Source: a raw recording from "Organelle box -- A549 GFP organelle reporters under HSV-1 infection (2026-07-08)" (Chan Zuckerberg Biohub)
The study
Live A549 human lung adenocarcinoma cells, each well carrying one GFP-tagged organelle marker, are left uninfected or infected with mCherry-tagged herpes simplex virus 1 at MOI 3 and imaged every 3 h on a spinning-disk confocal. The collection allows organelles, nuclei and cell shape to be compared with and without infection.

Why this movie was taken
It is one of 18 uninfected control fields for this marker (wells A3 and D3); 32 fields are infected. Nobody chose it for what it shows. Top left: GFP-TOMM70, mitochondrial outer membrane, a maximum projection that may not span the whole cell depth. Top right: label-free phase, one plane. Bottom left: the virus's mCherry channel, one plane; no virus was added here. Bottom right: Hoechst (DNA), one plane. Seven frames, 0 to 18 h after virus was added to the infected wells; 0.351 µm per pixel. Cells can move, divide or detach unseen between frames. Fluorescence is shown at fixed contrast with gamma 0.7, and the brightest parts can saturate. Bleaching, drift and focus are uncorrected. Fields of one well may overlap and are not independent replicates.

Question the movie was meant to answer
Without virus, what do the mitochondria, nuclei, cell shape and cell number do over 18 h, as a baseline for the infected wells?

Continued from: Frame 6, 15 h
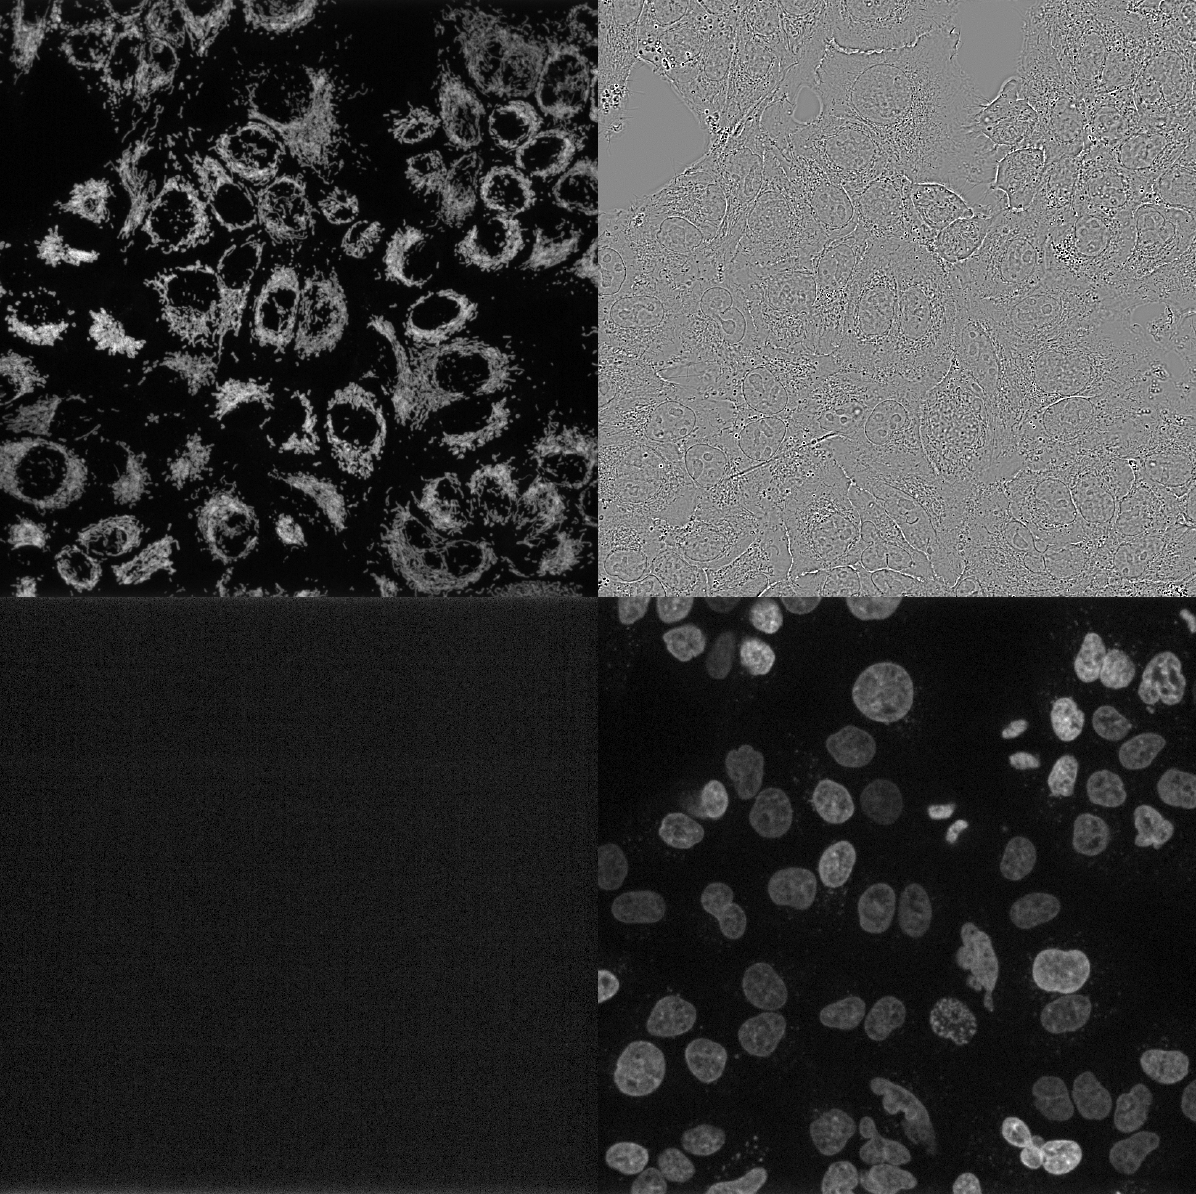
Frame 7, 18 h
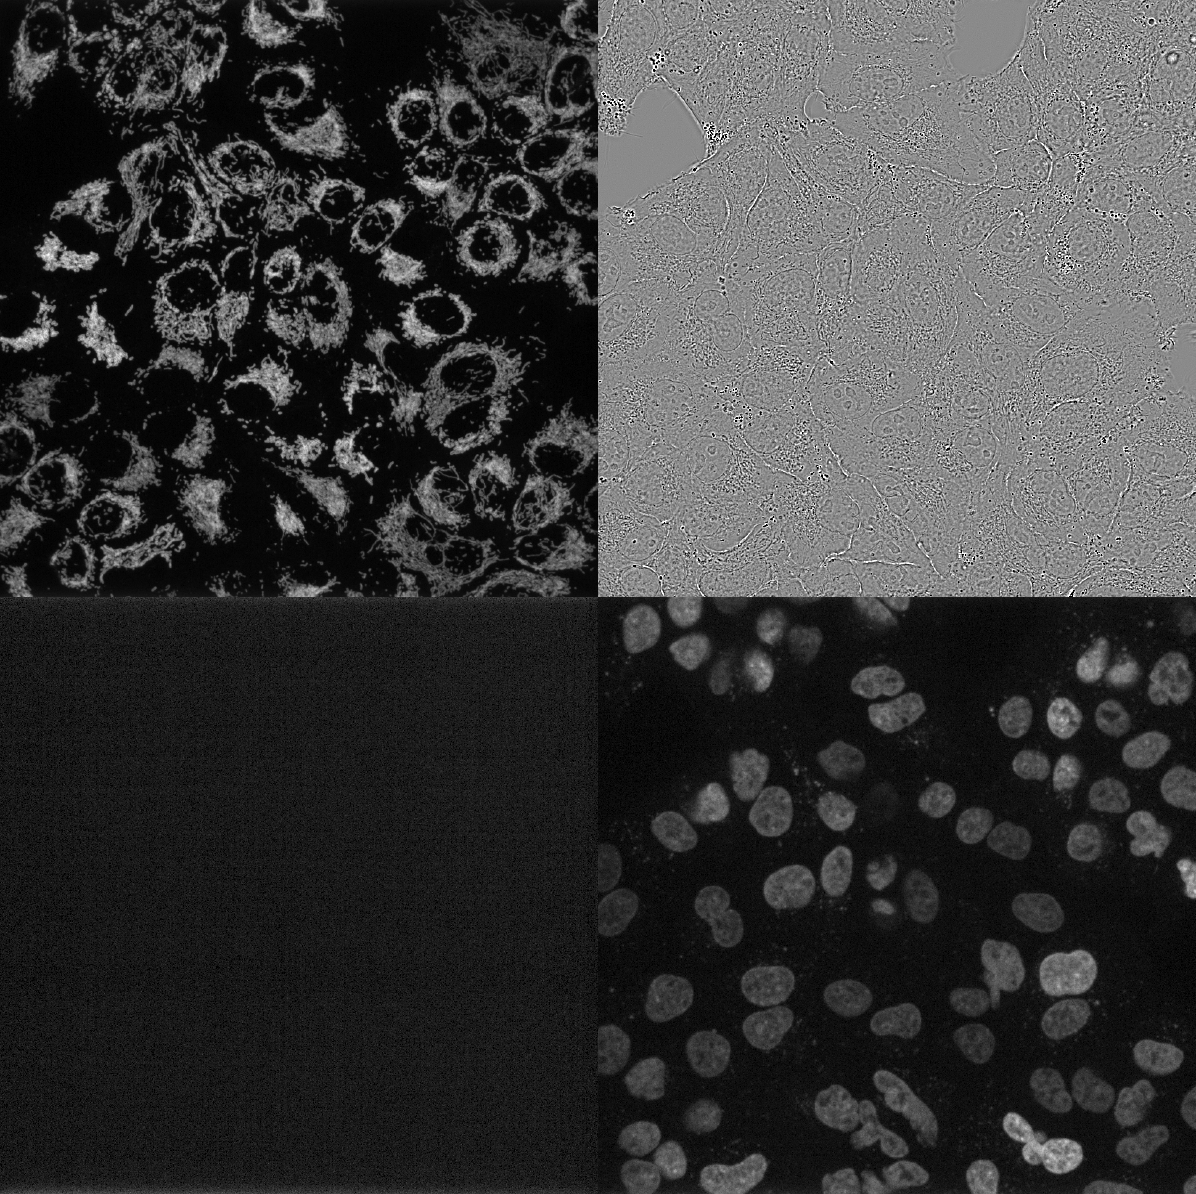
The uninfected cells are still dividing at 18 h, and the nucleus with discrete chromatin foci in the lower centre has become two smooth nuclei, supporting the prophase reading. Its mitochondrial ring is now two one-sided caps, one per daughter, so the perinuclear asymmetry returns within 3 h, probably as interphase microtubules regrow from the centrosomes.

Both late-division pairs from 15 h have flattened, with rounded nuclei and open mitochondrial rings. The large nuclei at the upper centre and lower left are each replaced by two, with separate networks, so both cells probably divided unseen; the upper-centre pair each hold about half the earlier Hoechst signal. Near the centre, one of two neighbouring nuclei has become two small DNA masses beside separate mitochondrial clusters: probably another late division, with one mass partly out of focus.

Bare substrate has fallen from about 25% of the field at 0 h to about 3%. The multilobed nucleus persists, as do other lobed nuclei at the upper right and lower centre, and mCherry stays at background. The baseline is therefore proliferation toward confluence, with transient mitotic remodelling and varied, sometimes abnormal interphase nuclei; no clear cell death is visible.

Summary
Uninfected A549 cells form a spreading, unsynchronised epithelial population that divides throughout 18 h. In interphase, GFP-TOMM70 shows mitochondria as perinuclear rings, one-sided caps or extended threads; these forms vary between neighbours and can interchange without division, as one cell right of centre shows from 3 to 12 h before it divides. Division reorganises nucleus, mitochondria and cell shape together, probably through mitotic kinases, DRP1-driven fission [PMC7998912] and microtubule remodelling.

At 3 h, one cell rounds, condenses its chromosomes and gathers short mitochondria around them; by 6 h two flattened cells have replaced it. Crumpled daughter nuclei at 6 h become larger and smoother by 9 h, while their mitochondrial rings open. A nucleus with condensed foci at 15 h is replaced by two smooth nuclei at 18 h. Late divisions at 0, 12 and 15 h show each daughter already holding mitochondria. Meanwhile bare substrate falls from about 25% to 3% of the field. Nuclei rise from about 43 to about 80, although migration through the field contributes an unknown share.

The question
The movie answers partly. Without virus, most mitochondria remain extended or perinuclear, with brief compaction around division (3, 12 and 15 h). Most nuclei remain smooth ovals, but condensed, crumpled and lobed forms occur at several times. Cells flatten, crowd and close gaps, and nuclear number nearly doubles. Three other control fields compared rise less, about 1.3- to 1.8-fold, so this field is at the fast end of those. No clear death is visible; one granule-packed body with mitochondria but no DNA in focus disappears between 9 and 12 h. mCherry stays at background, whereas in one infected field it rises from about 9 h.

Three-hour sampling makes many divisions inferred and could miss death or detachment. Median nuclear Hoechst brightness falls by about half in 18 h, and by similar amounts in the other controls, so it is not a stable baseline; bleaching, dye loss and dilution by division could all contribute. Other work finds mitochondria drawn toward the nucleus during HSV-1 infection [PMC11045090], but rings and caps are common here too, so rounding or mitochondrial clustering alone cannot identify infection.

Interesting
1. The lower-right multilobed nucleus keeps its linked lobes from 3 to 18 h while neighbours apparently divide, with roughly four to six times the Hoechst signal of the median nucleus. This could reflect failed chromosome segregation or cytokinesis followed by arrest. Persistence is clear; high DNA content is likely but dye uptake could exaggerate it, and arrest is uncertain. It is not alone: an upper-right nucleus also stays lobed. Lamin and γH2AX staining, p21 and longer tracking would test it.

2. Right of centre, two touching nuclei come to lie almost inside one mitochondrial outline, yet they are probably two cells pressed together. Their mitochondria are separate at 0 h, a boundary line runs between them in phase at 9, 15 and 18 h, and one nucleus stays about twice as bright. Mitochondrial outlines alone could therefore miscount binucleate cells. A membrane label with z-stacks, then photoactivation of mitochondria beside one nucleus, would settle it.

3. A dim nucleus in the upper centre is apparently replaced by two dim nuclei at 9 h, beside brighter neighbours, as if low Hoechst retention were inherited. Against this, two dim daughters nearby appear at 6 h from a nucleus of ordinary brightness and match their neighbours again between 12 and 18 h, so dimness can be gained and lost within hours. Changing focus, DNA content or dye efflux could explain it; an A549 side population with high ABCG2 has been reported [PMC6000669]. Confidence is low. Z-stacks, lineage tracking, an ABCG2 inhibitor and H2B-reporter normalisation would test this.

